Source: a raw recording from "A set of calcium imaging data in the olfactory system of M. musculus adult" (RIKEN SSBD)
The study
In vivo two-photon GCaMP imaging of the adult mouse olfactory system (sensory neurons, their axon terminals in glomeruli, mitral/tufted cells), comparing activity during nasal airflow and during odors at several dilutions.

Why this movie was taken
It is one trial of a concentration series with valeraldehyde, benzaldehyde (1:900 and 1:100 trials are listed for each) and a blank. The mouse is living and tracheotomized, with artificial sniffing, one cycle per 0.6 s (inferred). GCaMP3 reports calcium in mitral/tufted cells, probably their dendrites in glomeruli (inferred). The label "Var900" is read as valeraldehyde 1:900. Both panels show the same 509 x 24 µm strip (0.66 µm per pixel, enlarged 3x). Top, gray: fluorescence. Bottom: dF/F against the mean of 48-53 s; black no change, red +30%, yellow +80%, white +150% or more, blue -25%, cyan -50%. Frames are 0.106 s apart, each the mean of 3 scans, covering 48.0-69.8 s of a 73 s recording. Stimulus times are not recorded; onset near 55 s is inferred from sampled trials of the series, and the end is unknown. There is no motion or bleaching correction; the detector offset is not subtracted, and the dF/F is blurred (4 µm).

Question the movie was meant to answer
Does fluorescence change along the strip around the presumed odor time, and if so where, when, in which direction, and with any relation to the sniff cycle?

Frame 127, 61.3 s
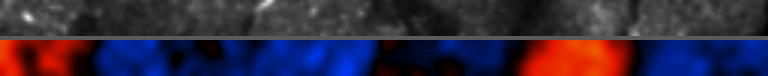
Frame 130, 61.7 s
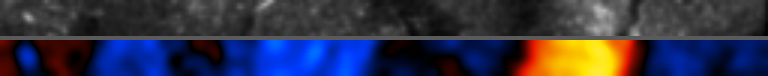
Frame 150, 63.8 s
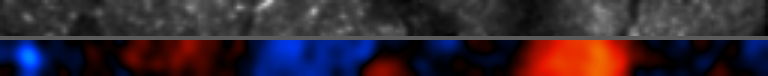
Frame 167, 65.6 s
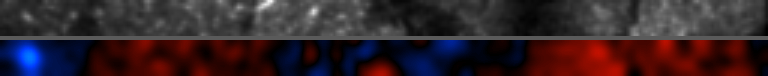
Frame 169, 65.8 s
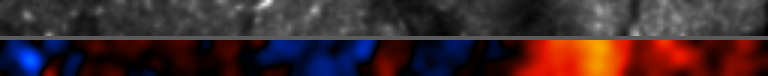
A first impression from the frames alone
A single compact structure goes dim at odor end and recovers over several seconds while the tissue around it stays near baseline. Seen: during odor the spot changes less than the tissue around it. From 61.7 s it becomes a discrete focus of loss, about 25% below baseline, persisting through 65.6 s. It is about 8% low by 68.6 s and within about 5% at 69.8 s, with little sniff rhythm. Neighbouring neuropil is only slightly low. Inference: one tonically active soma or thick dendrite may be silenced for longer than the surrounding dendritic population, which would be cell-specific post-odor inhibition. The spot's high resting fluorescence fits tonic calcium. A bright object slipping slightly out of focus would look similar, and small structural shifts occur elsewhere at about that time.

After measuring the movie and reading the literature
One bright glomerular structure dims after odor
After an odor stops, one small bright, sniff-driven structure in a mouse olfactory-bulb glomerulus falls well below its resting brightness and loses its sniff rhythm for about four seconds, while the tissue around it dips only mildly; both signs appear in two of four odor trials and in neither form in the single no-odor trial.

What cannot be tested comes first: there is no z-stack, no calcium-insensitive marker, no repeat of the same odor and dilution, and no cell label. The finding rests on one mouse and single trials.

The object is about 7 x 4.6 um, compatible with a small soma or a thick dendrite (inferred). At rest its brightness follows the 0.6-s sniff by about 10%; neuropil does so by about 3%.

When valeraldehyde 1:900 ends, the neuropil falls first (61.2 s) and the spot follows (61.5 s). From 62 to 65.6 s the spot is 54% below rest and its surround 21% (30% with a tighter ring). With the surround subtracted it has lost 62%, and it is still 28% down at 68-70 s. The dF/F panel agrees: -32% against -6%.

Focus is the main rival. The fitted width does not grow. The field shifts about one pixel, but brightness recovers without that shift reversing. The rhythm is the sharper test: simple dimming plus noise should leave 6-13% modulation, and 1.9% remains, indistinguishable from noise; it is back at 10.8% later. A small axial part is not excluded.

Across trials, the fall below rest with rhythm loss appears in 2 of 4 odor trials, both at 1:900. Benzaldehyde 1:900 is weaker: -26%, 3.4 SD of eight cycles, rhythm 3.1%. Valeraldehyde 1:100 is ambiguous: the gray core is 24% low while its surround rises 65%, but the dF/F panel shows no fall, the spot's shape changed and the rhythm stayed. Benzaldehyde 1:100 goes the other way, with the spot 44% above rest. The single blank is flat (+3%) with its rhythm intact.

Other results against the reading: per-cycle peak-to-peak modulation did not fall. The surround-subtracted rhythm also weakened during odor, and in the blank at 56-61 s without dimming, so rhythm loss by itself is not specific. The spot is not unique: 2 of 9 compact spots in this movie dim selectively, against 0 of 21 in the blank; other odor trials have 1 of 5, 3 of 14 and 4 of 12, mostly elsewhere.

Seen: a selective, reversible loss of brightness and sniff modulation. Untested: the cause. Inhibition, after-hyperpolarisation and reduced sensory drive all fit, and only an element with high resting calcium has much to lose.

The nearest paper opened, PMC3578271, describes sniff-locked juxtaglomerular cells inhibited during odor that resume firing promptly afterwards. What is left as new is the timing: loss beginning at odor end and lasting seconds. The source paper was not accessible.

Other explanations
1) Axial or lateral shift (10%).
- For: field-wide +1 px shift from 62 s; planes differ between trials; no z-stack; (100,12) brightens about 11-15% at the same time.
- Against: no broadening; recovery without reversal of the shift; similar drift without dimming in benzaldehyde 1:100; nearby spot (74,15) at -4 to 0%; fine structure still correlates 0.89-0.94 with baseline; the rhythm fraction falls below what pure dimming predicts. Dimming that left an unmodulated background in the core would lower the fraction too, so a small axial part is not excluded; the annulus-subtracted value (3.7% against 6.5% or more predicted) argues against it.

2) The whole glomerulus is suppressed alike and looks less affected because dim neuropil is diluted by background, or has little resting calcium to lose (20% as the main reason for the contrast).
- For: neuropil falls 20-30%.
- Against: offset 4 does not equalise the two; nearby bright spot (74,15) does not fall.

3) Bleaching or saturation (<2%): recovery in seconds, flat blank, no clipping in the dim period.

4) Reduced sensory drive after odor as the mechanism (about 35%): fits loss of rhythm; not separable from inhibition here.

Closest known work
Nearest: PMC3578271 (opened, passages): juxtaglomerular neurons in vivo with ON, OFF and INHIBITED responses; background firing locked to respiration in 12 of 13 cells; inhibited cells lose a median 88% of firing with a calcium fall. Same: a sniff-locked tonic element with calcium below rest. Differs: inhibition there is during odor and firing resumes rapidly at odor end; here the fall starts at odor end and lasts seconds. That timing is what is left as new.

PMC6597857 (opened, passages): artificial inhalation; suppression in 9% of mitral and 2% of superficial tufted responses; diversity among sister tufted cells; detection depends on baseline activity. Differs: phasic, per inhalation, GCaMP6f.

PMC5890244 (opened, passages): sister M72 mitral/tufted cells with excitation and inhibition; analysis restricted to the first sniff after odor onset.

PMC4219419 (opened, passages): mitral cells occasionally show off-responses; none in almost 1000 eTC-odor pairs.

PMC3610170 (opened, passages): glomerular GCaMP2 signals; no cell-level undershoot in the passages read.

PMC8275716 (opened, passages): inhibitory responses in fibre photometry; not spatially resolved.

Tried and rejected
- 'Single structure': rejected; 2 of 9 compact spots dim selectively here. By the same rule (core -20% or lower and at least 15 points below surround): blank 0 of 21, benzaldehyde 1:900 1 of 5, valeraldehyde 1:100 3 of 14, benzaldehyde 1:100 4 of 12. In benzaldehyde 1:900 the one hit is at (358,19), not this spot.
- Opposite sign to surround in valeraldehyde 1:100: weakened. The dF/F panel shows the spot at 0%, the fit narrowed and moved (sigma 4.5 -> 3.6, x 23.1 -> 21.9), and the rhythm was not lost (9.2%, null 8.7%).
- Per-cycle peak-to-peak modulation: not reduced; dominated by frame noise.
- Offset, clipping and repeated frames: do not explain the dim period.
- Averaging: each frame is 3 scans (0.106 s), far shorter than a 0.6-s sniff and the same throughout, so it cannot create a loss limited to 62-66 s. Smoothing and blur shrink the effect. The excerpt ends at 69.8 s, so full recovery is not seen. Strip is one plane, not a projection.

